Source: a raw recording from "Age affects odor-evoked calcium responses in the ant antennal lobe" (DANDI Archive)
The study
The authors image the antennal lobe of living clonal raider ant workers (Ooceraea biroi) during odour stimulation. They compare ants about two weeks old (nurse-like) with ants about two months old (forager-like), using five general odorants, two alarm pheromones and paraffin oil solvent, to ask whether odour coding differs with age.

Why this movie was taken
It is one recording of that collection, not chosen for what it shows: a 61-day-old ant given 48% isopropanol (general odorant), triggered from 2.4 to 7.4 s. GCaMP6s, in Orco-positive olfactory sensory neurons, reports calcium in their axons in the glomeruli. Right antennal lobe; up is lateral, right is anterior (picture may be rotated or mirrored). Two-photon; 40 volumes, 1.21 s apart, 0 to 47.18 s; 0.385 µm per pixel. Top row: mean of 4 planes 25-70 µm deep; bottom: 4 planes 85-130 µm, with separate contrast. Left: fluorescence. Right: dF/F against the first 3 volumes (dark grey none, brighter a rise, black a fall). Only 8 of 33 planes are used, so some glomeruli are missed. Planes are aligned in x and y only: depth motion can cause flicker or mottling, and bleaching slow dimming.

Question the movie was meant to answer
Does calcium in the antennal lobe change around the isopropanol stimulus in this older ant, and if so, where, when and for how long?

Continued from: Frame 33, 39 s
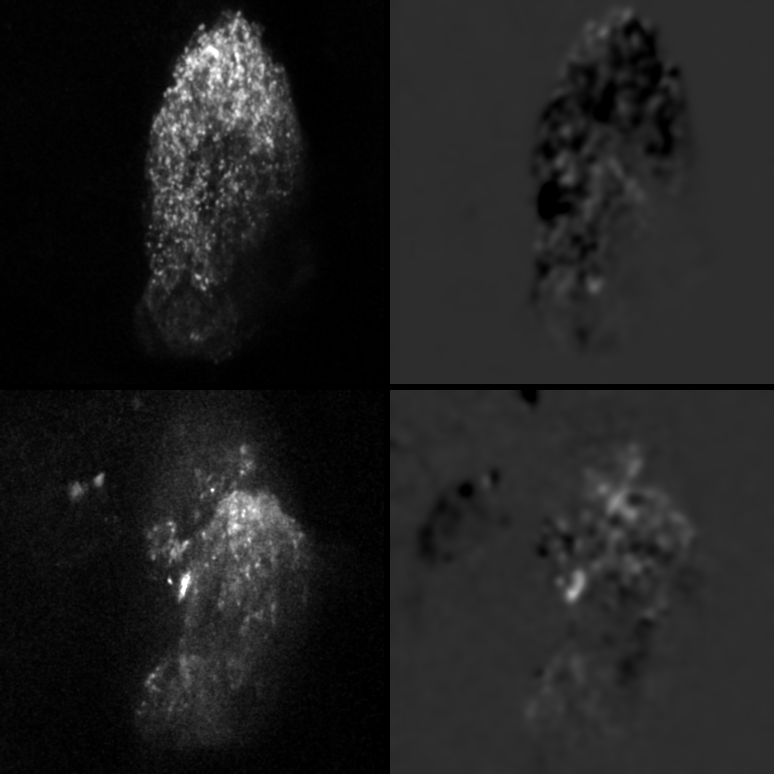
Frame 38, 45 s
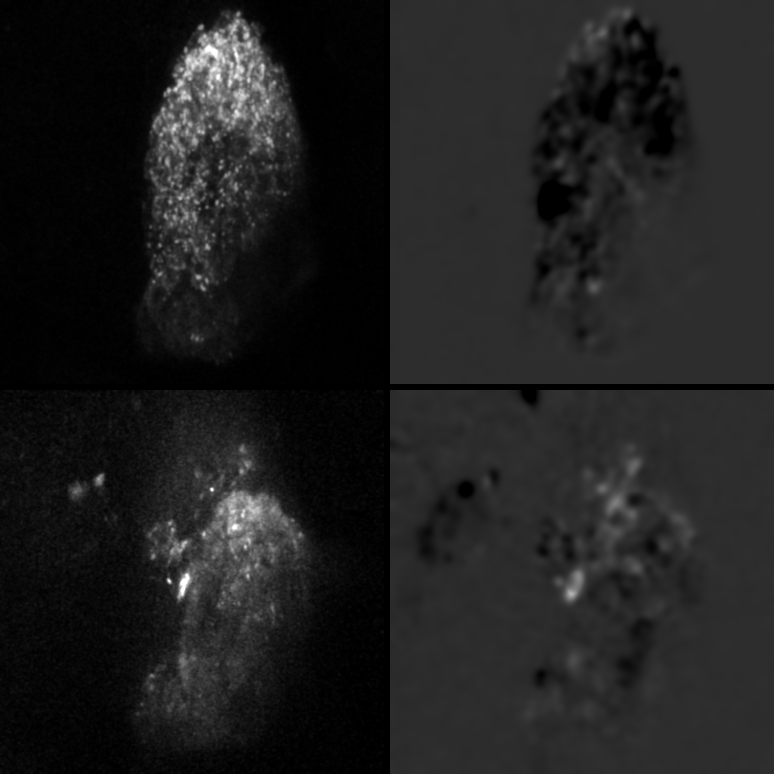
The sensory axons show no sign of renewed odour drive about 37 s after the trigger ended, and the lobe seems to have settled into a displaced position that still wobbles. Over the deep lateral cap a weak, patchy rise persists, smoother at 41 s and then broken by dark gaps at 44 s. In that same volume the fork lateral to the cap brightens sharply, to nearly 30%, and the posterior cluster sharpens into darker and brighter spots with little change overall; both largely reverse by 45 s. One-volume swings of bright and dark side by side fit axons moving through the imaged planes better than calcium clearing from terminals. They also show that cap and fork do not always strengthen together, as they did at 34-35 s.

The anterior-lateral superficial terminals darken further, probably from displacement plus some bleaching. The compact posterior patch deepens to about 40% below baseline, with most of that loss dating from around the odour. The early rises in the cap and medial neuropil therefore remain the only convincing isopropanol responses, with an end that movement hides.

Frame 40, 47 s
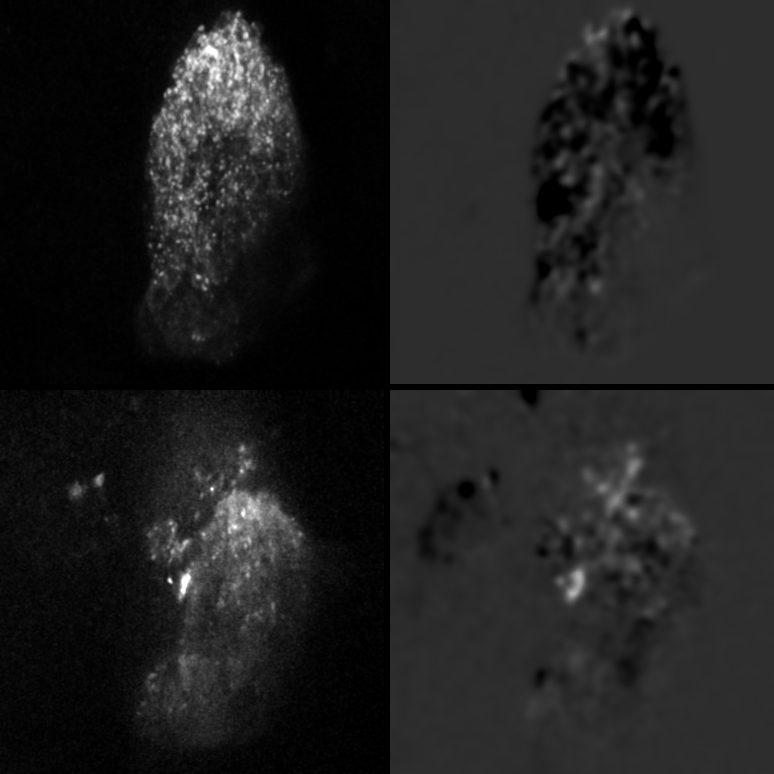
The sensory axons end the recording without a new odour response, nearly 40 s after the trigger ended. Over the deep lateral cap, small rises and falls lie side by side with no glomerular outline, while the fork lateral to it and the fibre on its posterior side stay bright. Superficial terminals remain coarsely mottled, with puncta away from their baseline positions. The lobe has therefore probably not returned to where it started, so the remaining signal cannot be read as calcium alone.

Taken together, isopropanol probably recruited a group of neighbouring glomeruli in the deep lateral cap and others at the medial end of the deep neuropil: calcium rose about 3.6 s after the trigger, peaked shortly after it ended and stayed raised for roughly 10 s more, before movement hid its end. Most superficial terminals showed no convincing rise; their dim medial end rose weakly, by about 12-18%, at 7-13 s. One compact posterior superficial patch lost about a third of its fluorescence from around the trigger and did not recover. One trial in 8 of 33 planes, without a solvent comparison, cannot show odour specificity or an effect of age.

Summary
Olfactory sensory neurons carry odour signals from the antenna to glomeruli in the antennal lobe. Odour opens their receptor-Orco channels and they spike, and GCaMP6s reports the calcium entering their axon terminals. At 0-1 s the axons were at rest, with only flicker that probably came from movement. A faint arc appeared at the lateral edge of the deep lateral cap at about 5 s. By 6 s, 3.6 s after the trigger, calcium had risen there as a ring with a medial branch, and by 7 s bright borders enclosed several darker cores, which suggests a group of neighbouring glomeruli. Patches at the medial end of the deep neuropil rose with the cap. The cap peaked about 30% above baseline at 8.5-10 s, just after the trigger ended, fell to half of that about 5 s later and was still raised at 17 s. The medial neuropil reached about 20%, and about 50% in its brightest patch. From 19 s the pattern lost its glomerular outline, and from 22 s movement dominated. Most superficial terminals showed no convincing rise, apart from a weak one at their dim medial end. They dimmed evenly by about 10% by 21 s even with puncta in place, probably from bleaching, and later displacement added to this.

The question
Yes, in part. Calcium very probably rose in sensory axons of the deep lateral cap and, dimmer in the picture, at the medial end of the deep neuropil: flat at 0 s, raised at 6 s and strong at 7 s. The same places respond in another isopropanol recording of this ant, several times more strongly (cap and medial neuropil both more than doubling) and with a wider superficial medial response, while 3-hexanone in this ant gives a different pattern. That makes movement an unlikely cause of the early rise. Isopropanol recordings from two other ants about 60 days old show no comparable focal rise in these planes, so the size and perhaps the place of the response vary between trials and animals. The rise outlasted the trigger by roughly 10 s, but its end is uncertain because the weaker, patchy signals at 21, 33 and 47 s mix calcium with movement. The true odour arrival time is not shown. Without a solvent comparison and with 8 of 33 planes, the movie cannot establish isopropanol specificity, the full set of responding glomeruli or an effect of age.

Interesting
1. The response formed bright borders around darker cores (6-17 s). Sensory terminals may be concentrated in glomerular rims, as in honeybees. Confidence is low: resting axon density could shape the same pattern, and in the same ant's stronger response the darkest core filled in. Higher-resolution imaging with a calcium-independent axon label, or electron microscopy, would test it.

2. The cap's calcium outlasted the trigger by about 10 s. The focus between the rims, the lateral rim and the branch faded by similar fractions, while a posterior-lateral spot held on longest. Lingering odour, continued firing or slow terminal clearance could explain the tail. The tail is fairly secure, and a slow one also follows the stronger response in the other recording, but its cause is not. Measuring odour at the antenna with a photoionisation detector, alongside antennal recordings and varied pulse lengths, would separate these.

3. A compact posterior patch of superficial terminals, about 15 by 12 µm, lost about a third of its fluorescence between the trigger and about 8 s, then stayed low. When puncta were back in their baseline positions (15-16 and 21 s) it was still a third down, against about a tenth around it, so displacement alone does not explain it. It began unusually bright beside its neighbours and ended level with them, as if activity in one glomerulus had died away. The fall preceded the cap's rise, so inhibition by odour is only one possibility, and local bleaching is another (moderate confidence in a calcium fall). The fibre beside the deep cap, by contrast, brightened while changing shape, which fits displacement. A longer baseline, a calcium-independent reference label with three-dimensional registration and no-odour trials would decide.

